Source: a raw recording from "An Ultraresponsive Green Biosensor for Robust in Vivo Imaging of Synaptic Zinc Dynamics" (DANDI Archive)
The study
Many cortical synapses release zinc together with glutamate. The authors express hpGRISZ, a genetically encoded green zinc sensor, by virus in neurons of mouse auditory cortex and test whether it can report sound-evoked synaptic zinc in vivo.

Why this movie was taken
It is one of several two-photon recordings, from different mice or fields, of responses to trains of sounds of different loudness, without drug. Male SOM-cre mouse GRISZ_05, age P73, field B, right auditory cortex; AAV9 hSyn-hpGRISZ, excitation 920 nm. Left panel: fluorescence (brighter with extracellular zinc). Right panel: change from each pixel's median over time, smoothed, dim pixels damped (mid-grey none, white +14.3%, black -14.3%). Broadband sounds, 100 ms each, at about 6 s (30 dB), 13 s (80 dB), 20 s (70 dB), 27 s (60 dB), 34 s (50 dB), 41 s (20 dB) and 48 s (40 dB). The clip runs 0-55.51 s, 140 frames, about 0.4 s apart. It is the mean of 10 repeats, already motion-corrected by the authors, with two raw frames averaged per frame, so single trials and fast changes cannot be seen. Bleaching is not corrected; abrupt bright or dark patches or bands can be tissue movement. No scale is given; the picture may be rotated or mirrored.

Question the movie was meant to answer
Does hpGRISZ fluorescence in this field change around the sounds, and if so, when, where and does it depend on loudness?

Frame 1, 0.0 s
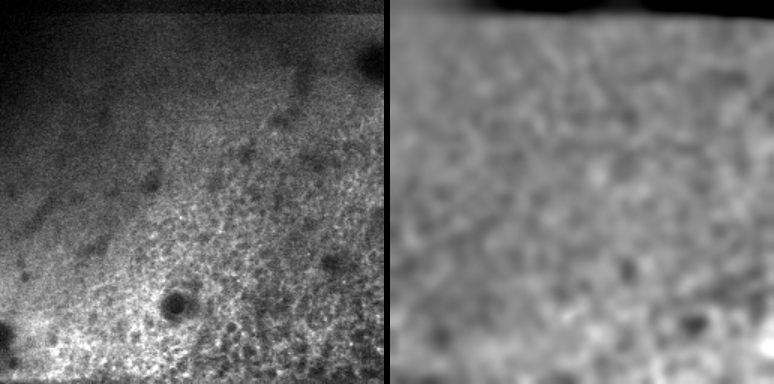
In this patch of auditory cortex, neurons display hpGRISZ, which reports extracellular zinc, so the signal comes mostly from neuropil, the felt of axons, dendrites and synapses. From other work, the transporter ZnT3 loads zinc into the glutamate vesicles of many cortical excitatory neurons. Spikes release both together, and the zinc then modulates nearby receptors, including inhibiting NMDA receptors (PMC5876454), before it is cleared. The experiment asks whether brief broadband sounds drive enough release to brighten the sensor, and whether louder sounds, which often recruit more neurons, drive more.

The tissue is now in its pre-sound baseline, about 6 s before the 30 dB sound. Sensor-bearing neuropil forms a bright, granular mesh over about half the field. It is brightest in a band around the large round vessel, and beyond that band lies a somewhat dimmer, cell-rich corner with many small dark holes, probably cell bodies whose interiors lack surface sensor. The larger dark discs and streaks are probably blood vessels. The dim, smoother region on the other side may be more superficial tissue in a tilted plane or have weaker expression.

The change map is mostly near its median, with positive patches of a few percent in the cell-rich corner and beside the round vessel, not in the brightest band. With no sound yet, these could reflect noise, less bleaching at the start, slight tissue displacement or spontaneous activity, so they are not evidence of evoked zinc.

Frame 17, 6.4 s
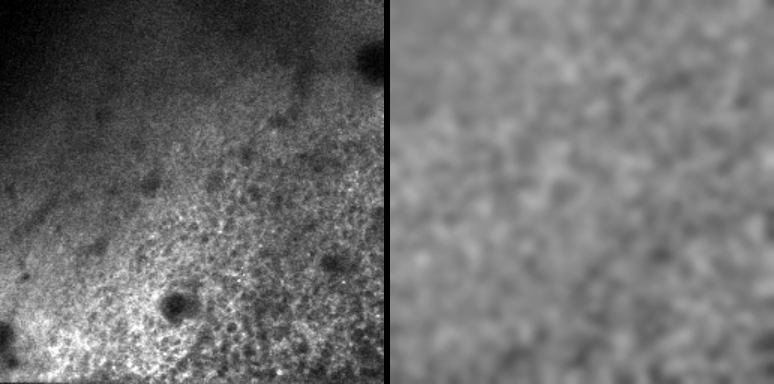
The cortex stays close to its resting level through the baseline, and the first sound, a faint 30 dB burst at about 6 s, has not clearly raised extracellular zinc by 6.4 s. The sensor-rich band does not brighten. At 6.0 and 6.4 s the smooth, dim neuropil becomes one to two percent lighter while the cell-rich corner turns faintly darker, a split too weak and too two-sided to read as zinc. A quiet sound may recruit too few zinc-releasing synapses to detect, but this frame falls only a few tenths of a second after the sound, so a slower or weaker rise remains possible.

The positive patches in the cell-rich corner and beside the round vessel at 0 s mostly fade over the first 1 to 2 s. Because they coincided with a dark strip along the field's edge, brief tissue displacement or its correction is now the likelier explanation than zinc release, with early bleaching a possible contribution. Cell-body shadows and vessels then hold their positions, so this is a usable reference for the louder sounds.

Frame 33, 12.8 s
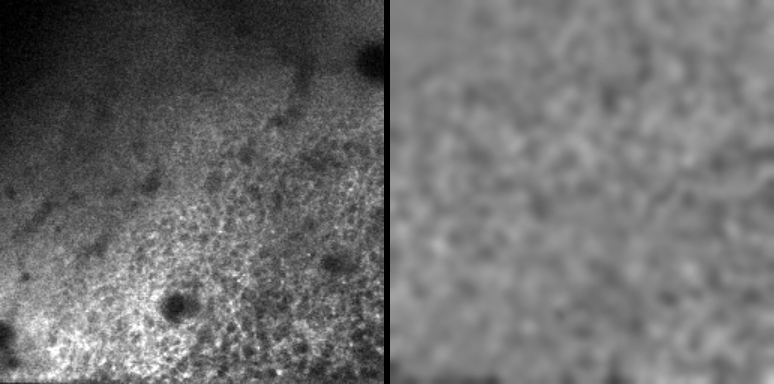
The cortex settles into a small, lasting tilt of signal after the 30 dB sound, which looks mechanical rather than like released zinc. From about 6 to 11.6 s the smooth, dim neuropil stays roughly 1.5 to 2.8% above its median while the cell-rich corner and the tissue beside the round vessel sit about 0.5 to 2% below. The tilt is strongest at 8.4 and 10.8 s, eases at 9.6 s, and is nearly gone by 12.0 s. The brightest band hardly changes.

Zinc release should brighten the sensor-rich mesh and not darken part of it. At 10.8 s a vessel-like streak also shows a dark edge paired with a light one, as expected when a structure slips sideways; the broader shading could come from a small shift in depth, opposite in sense to one that would lose cell bodies from the plane. Zinc confined to the dim tissue cannot be excluded, but it would not explain the simultaneous loss elsewhere. The mouse probably shifted posture in one or more of the averaged repeats.

At 12.8 s the cortex is quiet again just before the 80 dB sound, apart from a dark strip at the field's edge, giving a clean reference for the loudest stimulus.

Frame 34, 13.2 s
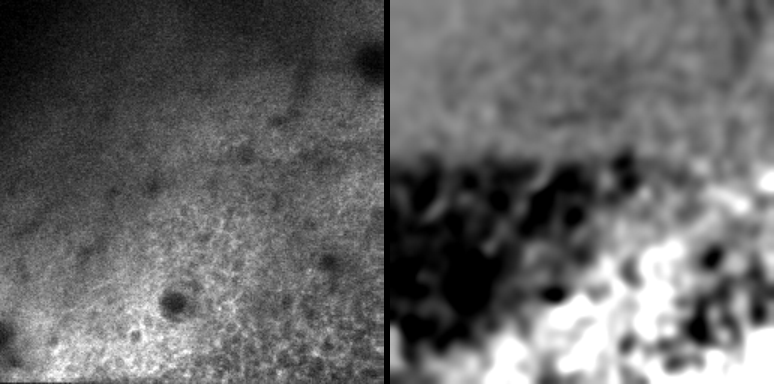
The mouse probably flinched at the 80 dB sound, moving its cortex under the microscope; this abrupt change is not readable as zinc release. Sensor signal falls by roughly 7% on average in the smooth, dim neuropil and just as much in part of the brightest band beside it, while it rises by about 13% beside the round vessel and unevenly in the cell-rich corner. The change map saturates in both directions. Synaptic zinc would not be expected to darken the most sensor-rich tissue. Many cell-body shadows blur or vanish, persisting mainly in the far corner of the cell-rich mesh, and the round vessel shifts slightly. That fits a shallower focal plane through tilted tissue, and supports the earlier guess that the smooth, dim region is more superficial.

The first-scanned part of the field is almost untouched, with a straight border, probably because the laser scans line by line and the movement began partway through a scan. To stand out this strongly in a ten-repeat mean, the movement was probably time-locked to the sound. Any zinc rise could be hidden beneath it, so the test is what remains once the tissue settles.

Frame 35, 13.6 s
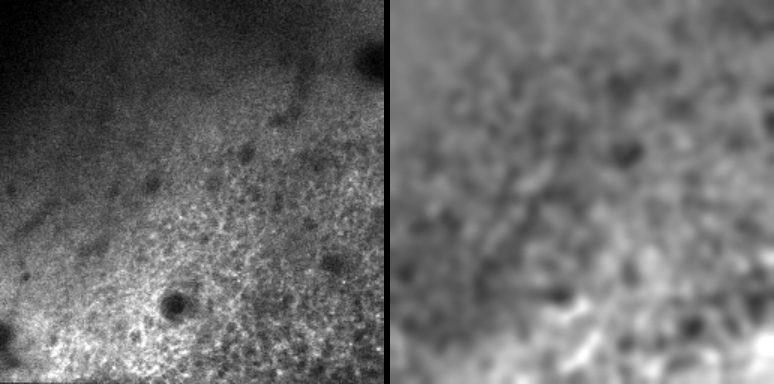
The cortex springs back more than halfway toward its resting position within about 0.4 s of the movement that came with the 80 dB sound, a quick rebound expected of a flinch rather than sustained locomotion. The cell-body shadows and the slender vessels regain much of their contrast, and the severe darkening shrinks to 2 to 3% below the median in both the dim neuropil and the brightest band. Such quick, joint recovery of structure and signal supports displacement over a chemical change, though the tissue is clearly not yet at rest.

The neuropil beside the round vessel remains about 5% brighter than its median and the cell-rich corner about 2%. Zinc from sound-driven synapses could contribute there, but the large round vessel still has a dark edge paired with a light one, so the tissue has not fully settled. The brightening also keeps the polarity of the 13.2 s disturbance, so residual displacement is probably at least part of it. Zinc becomes the better explanation only if the neuropil stays bright, or brightens more widely, after the vessel edges have realigned.

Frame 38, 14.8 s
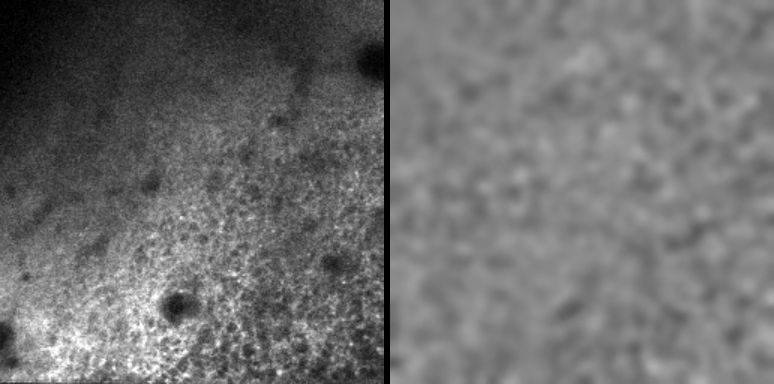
The cortex settles back to its resting position, and the neuropil brightening seen at 13.6 s goes with it, so it was probably mostly displacement. At 14.0 s the cell-rich corner and the tissue beside the round vessel are still lighter than their median, while the dim neuropil darkens again to about 6% below, most strongly along its border with the brighter mesh. By 14.4 s both sides have nearly levelled out together, and at 14.8 s only fine mottling remains, with cell-body shadows and vessels clear. The disturbance therefore lasts about 1.5 s in all, perhaps because the flinch had a second, smaller phase or varied in length between repeats.

By the test set earlier, the loudest sound leaves no obvious zinc rise about 1.8 s later. Zinc could still have been released and cleared during the movement, and a lasting, uniform rise of around 1% would be hard to judge by eye here.

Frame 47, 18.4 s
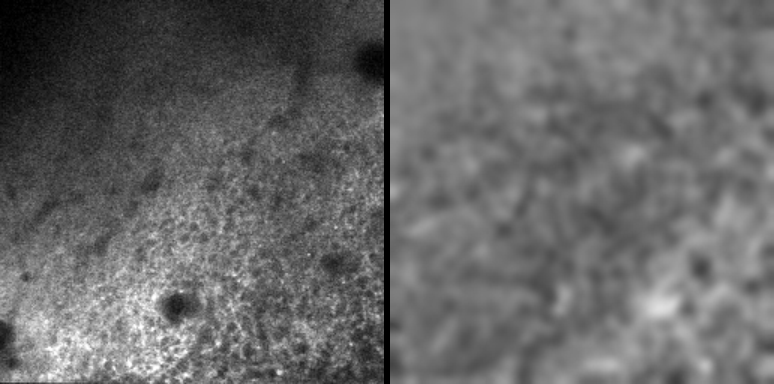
The cortex shows no delayed zinc rise in the five seconds after the 80 dB sound; small movements again account for what changes. From about 15.2 to 17.6 s the cell-rich tissue beside the round vessel is patchily darker while the dim neuropil is one to two percent lighter, the same polarity as at 8.4 and 10.8 s, probably a slight shift to a deeper plane.

At 18.0 s the pattern reverses, and by 18.4 s both the dim neuropil and the brightest band have darkened by 2 to 3%, while the cell-rich corner and a patch beside a small vessel brighten by about 1%. Cell-body shadows soften, consistent with a shallower plane. The change resembles a weaker version of the 13.2 s disturbance, yet no sound has played for about 5 s, so the mouse probably moved spontaneously in some repeats. The cells and vessels also slip very slightly sideways in the opposite sense to 13.2 s, so it may not be the same movement. Still, opposed brightening and darkening can occur without a sound, which further weakens any zinc reading of the 13 s brightening. It also leaves the tissue unsettled shortly before the 70 dB sound.

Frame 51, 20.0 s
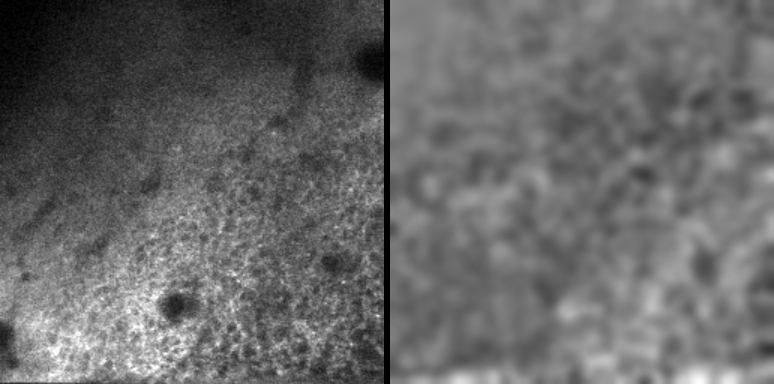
The cortex recovers only partly from the spontaneous movement before it begins to shift again around the time of the 70 dB sound. The dim neuropil returns to near its median by 19.2 to 19.6 s, but the brightest band stays about 1.5 to 2% below its own through 19.6 s and the tissue beside the round vessel stays slightly bright. So the tissue is still displaced as the sound arrives, and the concern about an unsettled baseline stands.

At 20.0 s the dim neuropil darkens slightly along its border, the brightest band dips a little further and the cell-rich side lightens, a faint version of the polarity seen at 13.2 and 18.4 s. The brightest change is a narrow, straight strip at the last-scanned edge of the field. Synapses would not release zinc along such a line, so displacement or its correction is more likely; possibly a flinch is starting as the last scan lines are recorded. Because the sound comes at about this moment, the frame cannot show whether it evokes zinc.

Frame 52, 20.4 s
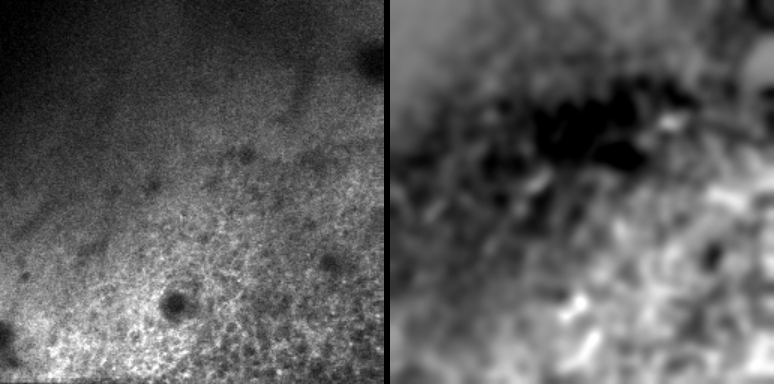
The mouse probably flinches at the 70 dB sound as it did at 80 dB, shifting its cortex under the microscope and supporting the 20.0 s guess that a movement was just starting. Within 0.4 s the dim neuropil falls by about 11 to 13%, past the map's limit along part of its border, while the tissue beside the round vessel and the cell-rich mesh brighten patchily by 2 to 5%. The brightest band, already low before the sound, sinks only a little further. This repeats the 13.2 s polarity, and zinc release alone would not explain the darkening.

The anatomy changes too: some cell-body shadows near the border fade while another sharpens, and the slender vessel loses contrast, consistent with a shift of plane. More cell-body shadows survive in the cell-rich mesh than at 13.2 s, so the shift is probably smaller.

Movement has now accompanied both loud sounds but not the 30 dB one, as a startle-like reflex or sound-evoked twitch would predict. Both times the cells and vessels slip slightly the same way, unlike the spontaneous shift at 18.4 s, which makes coincidence less likely. Some brightening in the dense neuropil could be zinc, but it cannot be separated from displacement here.

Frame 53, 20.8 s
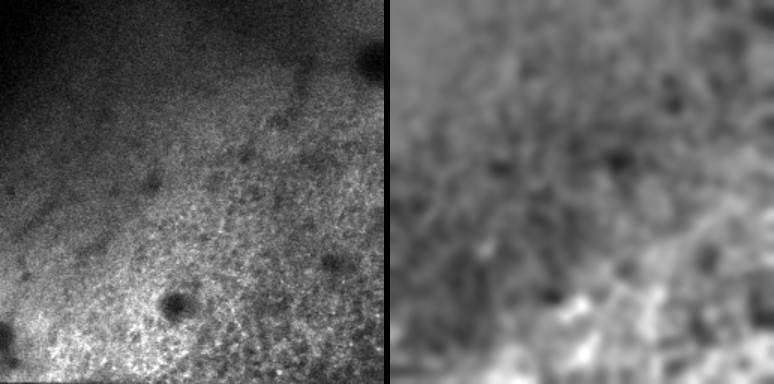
The cortex rebounds from most of the movement at the 70 dB sound within 0.4 s, but has not fully settled. The dim neuropil, past the map's dark limit at 20.4 s, recovers to about 4% below its median, and the brightest band remains about 2 to 3.5% low. Zinc clearance would not explain the rise in the dim neuropil, because it should dim the sensor; tissue returning toward its resting plane would.

The neuropil beside the round vessel stays about 5% bright and the cell-rich corner about 2%, as they did at 13.6 s. Zinc released by sound-driven synapses could contribute, but the large round vessel still has a dark edge opposite a light one, so it remains displaced. Many cell-body shadows in the cell-rich corner also look slightly less distinct than at 20.4 s, perhaps because the plane still differs there or because the averaged repeats were out of register. Fewer unlabelled cell bodies in the plane would brighten this neuropil without any zinc. As after 80 dB, the test is whether the brightness outlasts the vessel's realignment.

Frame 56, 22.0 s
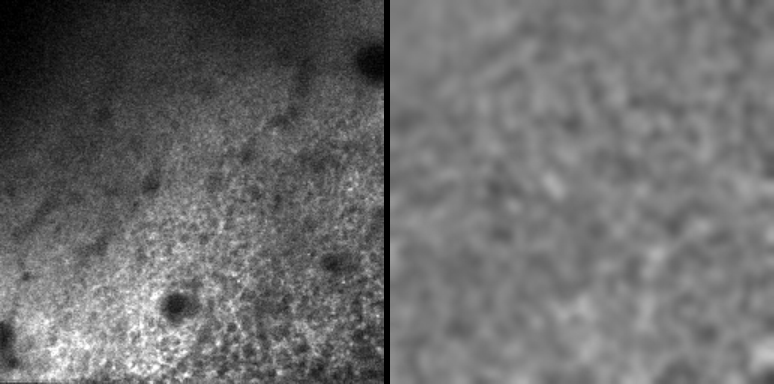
The cortex settles fully after the movement at the 70 dB sound, and the dense neuropil loses its extra brightness along with it, so most of that brightness was probably displacement rather than zinc. The dense mesh is still brighter than its median at 21.2 s, weaker at 21.6 s and almost level at 22.0 s. Over the same frames the dimmer neuropil climbs back to its median, and the large round vessel's paired dark and light edges fade. By 22.0 s the cell-body shadows in the dense corner are crisp again.

The test set at 20.8 s therefore comes out as it did after 80 dB: the brightness does not outlast the vessel's realignment. This recovery is more gradual, which might suggest zinc being cleared, but the vessel edges fade just as slowly, so a slower return of the tissue, or movements of varied length across repeats, explains it better. A small zinc transient with the same time course remains possible. About 2 s after the sound, no obvious rise is left.

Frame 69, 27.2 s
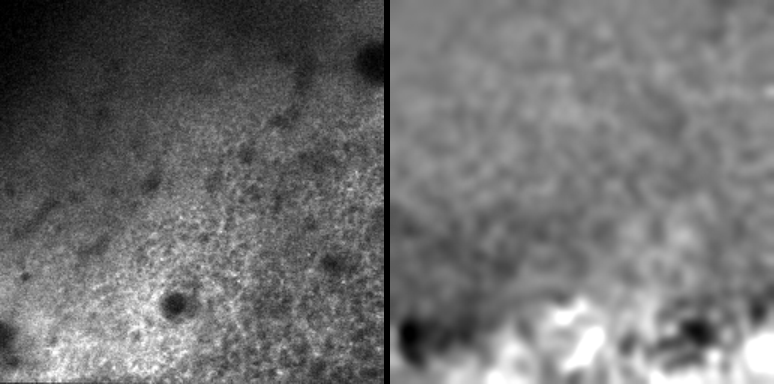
The mouse probably flinches again at the 60 dB sound, displacing its cortex just as this frame's last scan lines are recorded. Weaker shading appears partway across the field, but the strip of neuropil along the last-scanned edge changes past the map's limits in both directions. It brightens in patches, by about 9% beside the round vessel, yet darkens beside the vessel at the field's edge and within the cell-rich mesh, where cell-body shadows also blur. Zinc release alone would not produce that mixture or follow the scan; as at 13.2 s, movement beginning mid-scan would.

Before this, the neuropil stays near its median from 22.0 s except for a faint, one to two percent tilt at about 24.4 to 25.6 s, dim side darker, with cell bodies still sharp. It has mostly eased by 26.4 s, so there is no obvious delayed zinc rise after 70 dB and the baseline is nearly clean.

Movement has now accompanied all three louder sounds, and the cells and vessels slip the same way each time, making coincidence less likely. Its size cannot yet be compared across loudness, because this frame catches only the onset; any zinc signal within it remains inseparable.

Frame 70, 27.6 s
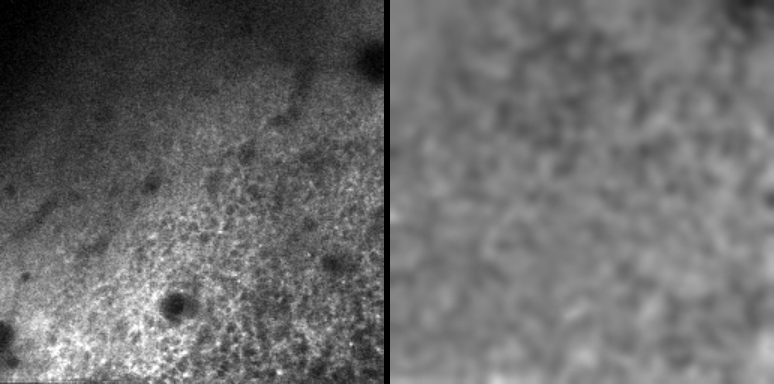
The cortex is almost back at its resting position within 0.4 s of the movement at the 60 dB sound. The strip of neuropil that exceeded the map's limits in both directions is nearly level, and cell-body shadows in the dense mesh are sharp again. Only faint darkening remains in part of the dimmer neuropil and beside the vessel at its far corner. Those parts are scanned early, so they may have caught the end of the movement.

The flinch was therefore briefer than after 80 and 70 dB, when the dense neuropil stayed bright for about another second. A startle-like reflex that weakens with loudness would fit, although the peak displacements still cannot be compared.

This is also the cleanest look yet at the tissue soon after a louder sound: roughly 0.6 s later, the dense neuropil shows no obvious zinc rise. Its longer brightening after 80 and 70 dB thus again looks mostly mechanical, though weaker zinc release at 60 dB could also leave less to see.

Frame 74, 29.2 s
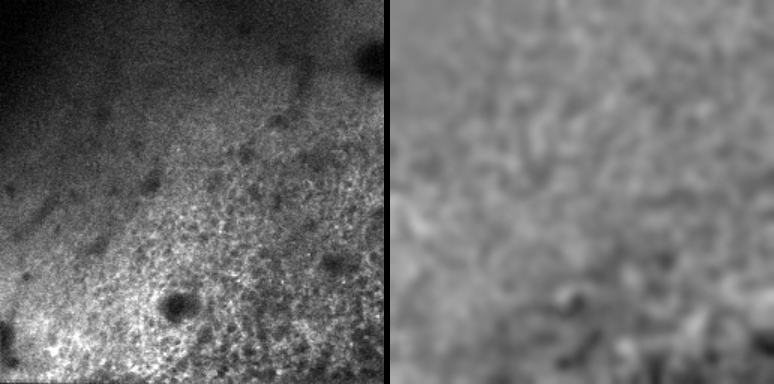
The cortex stays quiet for nearly two seconds after the 60 dB sound, then moves again, with no zinc rise in between. From 28.0 to 28.8 s both the dense and the dimmer neuropil lie near their median, with cell bodies crisp. That undisturbed stretch argues against an obvious slow zinc response to this sound, though a rise well under 1% would still escape detection.

At 29.2 s the cell-rich neuropil darkens in patches, by about 2% beside the round vessel, while the dim neuropil lightens slightly. Zinc release should brighten the sensor, so this looks like the deeper-plane shifts at 8.4, 10.8 and 16.0 s, probably another small spontaneous movement. Sound-driven vessel dilation could also dim the neuropil at about this delay. The large round vessel gains a light edge on one side and a dark one on the other, which suggests it slipped sideways; its dark profile also measures some 7% larger than just after the sound, as it did at 16.0 s, so some widening, or a deeper cut through it, is not excluded.

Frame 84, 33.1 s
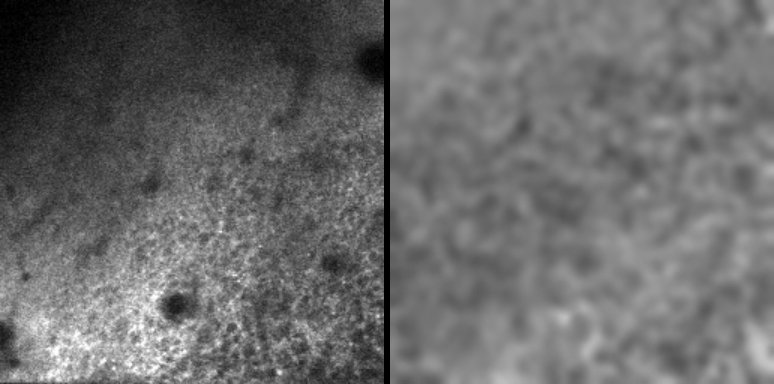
The cortex recovers from the 29.2 s movement and then rests, with no delayed zinc rise in the five seconds or so after the 60 dB sound. The dark patches in the cell-rich neuropil mostly lift by 30.0 s, leaving faint darkening that fades by 31.1 s, and the large vessel's paired edges disappear. Sound-driven vessel dilation usually lasts for seconds, so this fairly rapid recovery makes it less likely and favours a brief displacement. The neuropil then stays near its median through 32.3 s, with cell bodies crisp.

At 33.1 s the dim neuropil and the brightest band darken by 1 to 2% while patches beside the round vessel brighten by a similar amount. Cell-body shadows soften slightly, so this resembles a weak version of the 18.4 s shift to a shallower plane. It comes about a second before the 50 dB sound, so it is probably another spontaneous movement, not evoked zinc. The best reference so far for that sound is 31.1 to 32.3 s.

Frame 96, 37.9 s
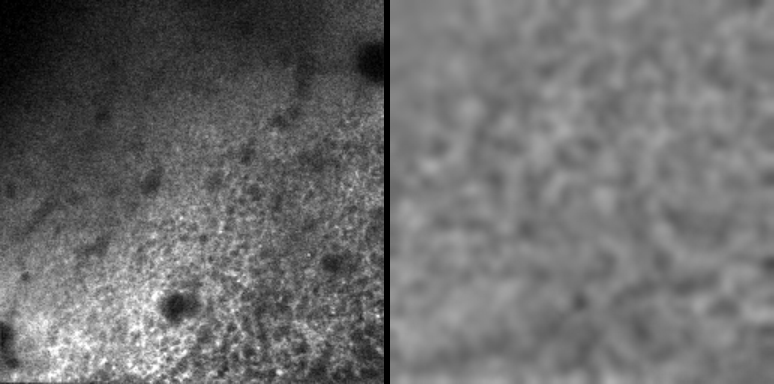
The mouse probably makes a small, brief movement at the 50 dB sound as well. At 33.9 s the neuropil is near its median, giving a closer baseline than 33.1 s. At 34.3 s, a few tenths of a second after the sound, the dim neuropil darkens by about 3% and the near edge of the brightest band by about 1%, while the cell-rich side lightens faintly, and cells and vessels slip slightly in the same direction as at 80, 70 and 60 dB. The change is about half as strong as at 60 dB.

A weaker unevenness lingers: through 35.5 s the brightest band stays about 1% low while patches beside the round vessel are about 2% bright. All of this has mostly levelled by 36.3 s. Slow zinc release could in principle contribute to the bright patches, but it would not darken the rest. One bright patch also overlaps the vessel, where no sensor is expected, and the pattern resembles the movements at 18.4 and 33.1 s, which had no sound.

Movement thus weakens with loudness but does not vanish at 50 dB, as expected of a graded twitch. In other mice, tones as soft as 50 dB evoke whisker twitches (PMC13326863). From 36.3 to 37.9 s the cortex stays near rest, with no obvious delayed zinc rise.

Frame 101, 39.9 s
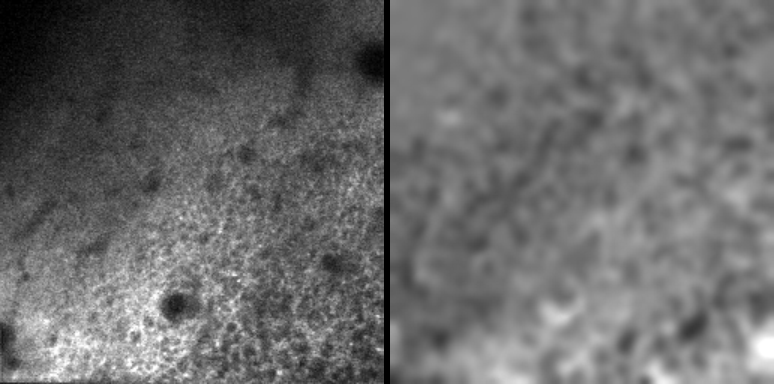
The cortex stays close to rest from 37.9 to 39.5 s, then probably shifts with another spontaneous movement at 39.9 s, about a second before the 20 dB sound. The only earlier change is a brief dip at 38.7 s, when the brightest band and the cell-rich corner both fall by about 1 to 1.5%, the wrong direction for zinc release; it is gone by 39.1 s. No obvious delayed zinc rise follows the 50 dB sound over about five and a half seconds.

At 39.9 s the dim neuropil darkens by about 2.5% while patches of the cell-rich mesh and the tissue beside the round vessel brighten, the same polarity as at 18.4 and 33.1 s. A bright crescent lies along the round vessel's lower margin, overlapping its shadow, and a strongly bright patch sits near a dark one in the cell-rich corner. Vessel and cell-body shadows moving relative to the labelled neuropil would produce this; zinc release alone would not. A spontaneous burst of zinc release could be mixed in but cannot be separated. The better baseline for the 20 dB sound so far is therefore 39.1 to 39.5 s.

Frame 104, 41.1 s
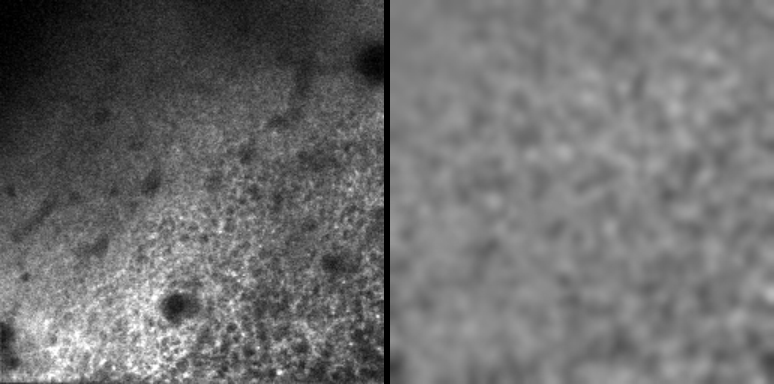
The cortex returns to rest after the spontaneous movement, then stays still as the faintest sound, 20 dB, plays at about 41 s. By 40.3 s the crescent at the round vessel's lower margin is gone and the brightest band is nearly level, but the most superficial, dim neuropil is still about 2.5% low and weak paired light and dark patches linger in the cell-rich corner; all have nearly levelled by 40.7 s. The neuropil and vessel margin recovering within about 0.8 s again favours displacement over a burst of zinc release and clearance.

At 41.1 s the sensor-bearing neuropil shows only fine mottling, with cell bodies and vessels sharp, so neither a flinch nor an obvious zinc rise is visible. No flinch would fit a reflex that needs a louder sound, as at 30 dB. However, this frame falls so close to the sound that a response may not have begun. The 40.7 s frame now gives a closer baseline than 39.1 to 39.5 s for judging what follows.

